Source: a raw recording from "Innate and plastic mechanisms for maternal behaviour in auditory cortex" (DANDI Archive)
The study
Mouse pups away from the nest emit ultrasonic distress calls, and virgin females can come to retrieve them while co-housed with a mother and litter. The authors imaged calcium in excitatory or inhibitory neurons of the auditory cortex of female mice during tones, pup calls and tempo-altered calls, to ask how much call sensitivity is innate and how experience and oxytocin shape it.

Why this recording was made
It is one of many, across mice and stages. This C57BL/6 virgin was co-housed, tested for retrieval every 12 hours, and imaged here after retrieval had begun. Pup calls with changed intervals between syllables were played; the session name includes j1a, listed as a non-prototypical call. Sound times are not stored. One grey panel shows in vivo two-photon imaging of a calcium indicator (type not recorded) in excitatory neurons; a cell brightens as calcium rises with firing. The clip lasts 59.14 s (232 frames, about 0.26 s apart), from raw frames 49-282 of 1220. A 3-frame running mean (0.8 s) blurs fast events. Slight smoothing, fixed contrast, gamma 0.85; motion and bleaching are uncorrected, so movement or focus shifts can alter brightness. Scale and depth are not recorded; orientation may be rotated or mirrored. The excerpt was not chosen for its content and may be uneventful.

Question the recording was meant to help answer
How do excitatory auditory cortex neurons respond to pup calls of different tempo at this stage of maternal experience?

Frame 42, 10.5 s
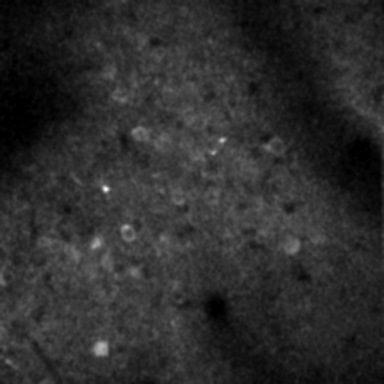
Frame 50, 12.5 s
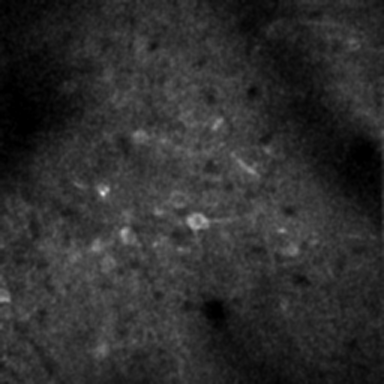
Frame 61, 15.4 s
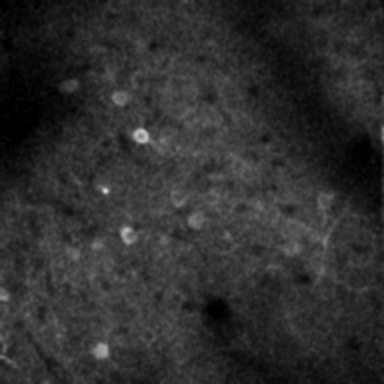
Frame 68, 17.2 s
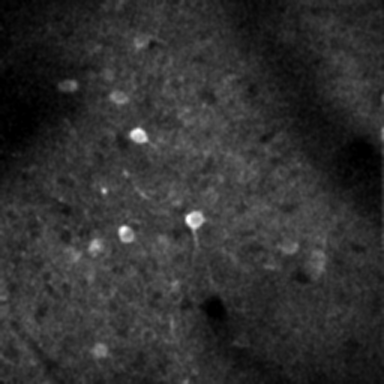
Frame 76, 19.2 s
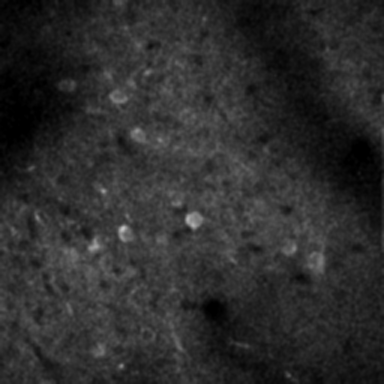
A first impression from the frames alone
Two thin-process groups may recur about every 10 s with a fixed lag. The notes treat these as separate reappearances. In the sampled frames, the small soma and/or short far-left and bottom neurites stand out near 10.0, 30.2, 40.5 and 49.9 s, with a weaker set of neurites at 19.2 s. The short segments beside the vessel stand out near 23.6, 33.8, 43.8 and 54.0 s, about 4 s after the first group, and a branch is lit there at 3.8 s. Spacing near 10 s could reflect a playback trial interval, an infraslow cortical rhythm or a slow cyclic depth change. Caveats: about 13-14 s lacks clear vessel segments, bottom neurites also appear at 6.1-6.7 s, and vessel segments are still lit at 45.8 s. Uneven sampling limits timing to about 1 s. The rhythm is an inference from few cycles and may be chance.

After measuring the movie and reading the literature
Ten-second flashes of thin processes probably follow playback
In one mouse's hearing cortex, a few thin nerve-cell branches tend to light up at the same point of an exact 40-frame (10.24 s) cycle in all three recordings examined, so their beat probably follows the sound-playback schedule, which is not stored; a second set said to follow 4 s later keeps no steady beat.

The cause cannot be tested directly: no sound times are stored and only 59 s of the recording is available. What follows on timing is seen; that sound drives it is inferred.

The first reader saw two sets of thin processes in a co-housed virgin's auditory cortex come on about every 10 s, the second about 4 s after the first. One half holds.

The first set does flash regularly. In this clip the two far-left neurites light in 5 of 5 and 4 of 5 cycles of 40 frames, the small soma in 4 of 5 and the bottom neurite in 3 of 5, though off-phase flashes also occur (3 of 8, 2 of 6, 4 of 8, 6 of 9). With the period left free, 40 raw frames (10.24 s) is best (group p<0.001; far-left sites 0.004 and 0.006; bottom neurite and soma not significant alone). Discrete processes light, not the whole field.

The second set, segments beside the vessel, flashes irregularly (p=0.89). Its 4 s lag is unremarkable under circular shifts (p=0.18), and one event sits on a movement spike.

What sets the beat? Two other recordings show the same field in the same mouse. Counting frames from the start of each file, the far-left sites favour the same seventh of the cycle: 63% and 46% of onset signal against 18% by chance, p=0.009 in each. This was not a blind test, because those traces had been viewed first. They are less faithful there: 3 of 6 and 4 of 6 cycles for one site, 2 of 6 and 3 of 6 for the other. A clock restarting with each file is unlikely to be an infraslow rhythm. Movement does not share the phase, and the far-left traces track neither sharpness nor neuropil. Averaging over 0.8 s cannot make a 10 s beat. The likeliest cause is the playback schedule; a trigger click would look the same, and 5.12 s trials answered only sometimes are possible.

The claim stops at these few sites in one mouse. Over all active sites 16-22 of 147 keep phase at exactly 40.0 frames, but no pair of recordings shows this alone, blindly chosen sites predicted one recording and not the other, the whole population is not locked in this clip, and three other mice show nothing at this phase.

Sound-responsive thin processes are known from auditory cortex (PMC5614559). The source paper measured call responses but could not be opened. The result is a probable, ordinary stimulus response read without its log; its use is that playback timing may be recoverable from frame counts.

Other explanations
1. Infraslow cortical rhythm near 0.1 Hz, about 0.08. For: period in range. Against: same file-clock phase of group A in three files; neuropil median has R2 of only 0.08 at 40 frames.
2. Cyclic depth or motion artefact, about 0.05. For: V at 54.3 s sits on a movement spike; image correlation is lower before 17 s. Against: far-left traces correlate weakly with shift (-0.00 to 0.28), neuropil (0.04-0.08) and sharpness (-0.02 to -0.05); movement is not locked to the phase (p=0.71, 0.24, 0.13). No z-stack, so a sound-evoked small depth twitch is not excluded.
3. Chance among hand-picked sites, about 0.07 for A: against it, the repeat in two other recordings. For V and the lag, chance is preferred.
4. Locking to equipment (trigger click, light) rather than calls: same statistics, cannot be separated without the log; included in the 0.8 for schedule locking.
Processing: the 3-frame running mean (0.8 s) widens events and shifts onset by about a frame; fixed contrast and gamma change height, not timing. None can create a 10 s beat or align phase across separately excerpted files. Two-dimensional sectioning makes neurites look isolated, and a 59 s excerpt gives only 5 full cycles, which is how V could look rhythmic.

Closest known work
Nearest opened: PMC5614559 (thalamic axons in mouse auditory cortex, eLife 2017; passages read). Same: sound-responsive thin processes under two-photon imaging, next to unresponsive ones. Differs: tones with known times, labelled thalamic axons. Left as new: only the recovery of a 40-frame schedule from process timing in files without sound times.
- PMC7677212 (Schiavo et al. 2020, source): tried, not available. Same preparation and call responses per the abstract; rest unknown.
- PMC2214813 (sparse representation of sounds): abstract opening only. Same: few neurons engaged by a sound. Differs: electrode recording.
- PMC10372447 (corticocollicular neurons): opened, passages read. Same: two-photon auditory cortex, responsive units defined. Differs: labelled projection somata.
- PMC13321355 (maternal experience and infant cries): opened, passages read. Same: pup calls, co-housing. Differs: brain-wide mapping.
- PMC6618552 (Rothschild 2013): tried, not available.
- PMC6198276 (infraslow review): abstract opening only; represents the rival rhythm.

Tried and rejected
- Whole-field onset periodicity in this clip: none at 20 or 40 frames (p=0.49, 0.24); nominal best 26.5 frames.
- A wider locked population: an earlier draft leaned on 18 of 147 sites (14 of 105 outside A). It needs all three recordings together; every pair fails, so it is now supporting evidence only.
- 20-frame (5.12 s) spacing: 13 of 147, p=0.065; far-left (12,230) fits it (phases 3.0, 3.7, 2.2), so 5.12 s trials with responses on some of them are not excluded.
- V locked at mid-cycle: phases 21, 28, 19 for (160,317), p=0.23.
- Other mice: NV54 has a population onset peak at 39.5 frames, but not at this phase (p=0.91).
- Sinusoid fit gave 41-43 frames for A; unsuited to brief pulses, so folding was used.

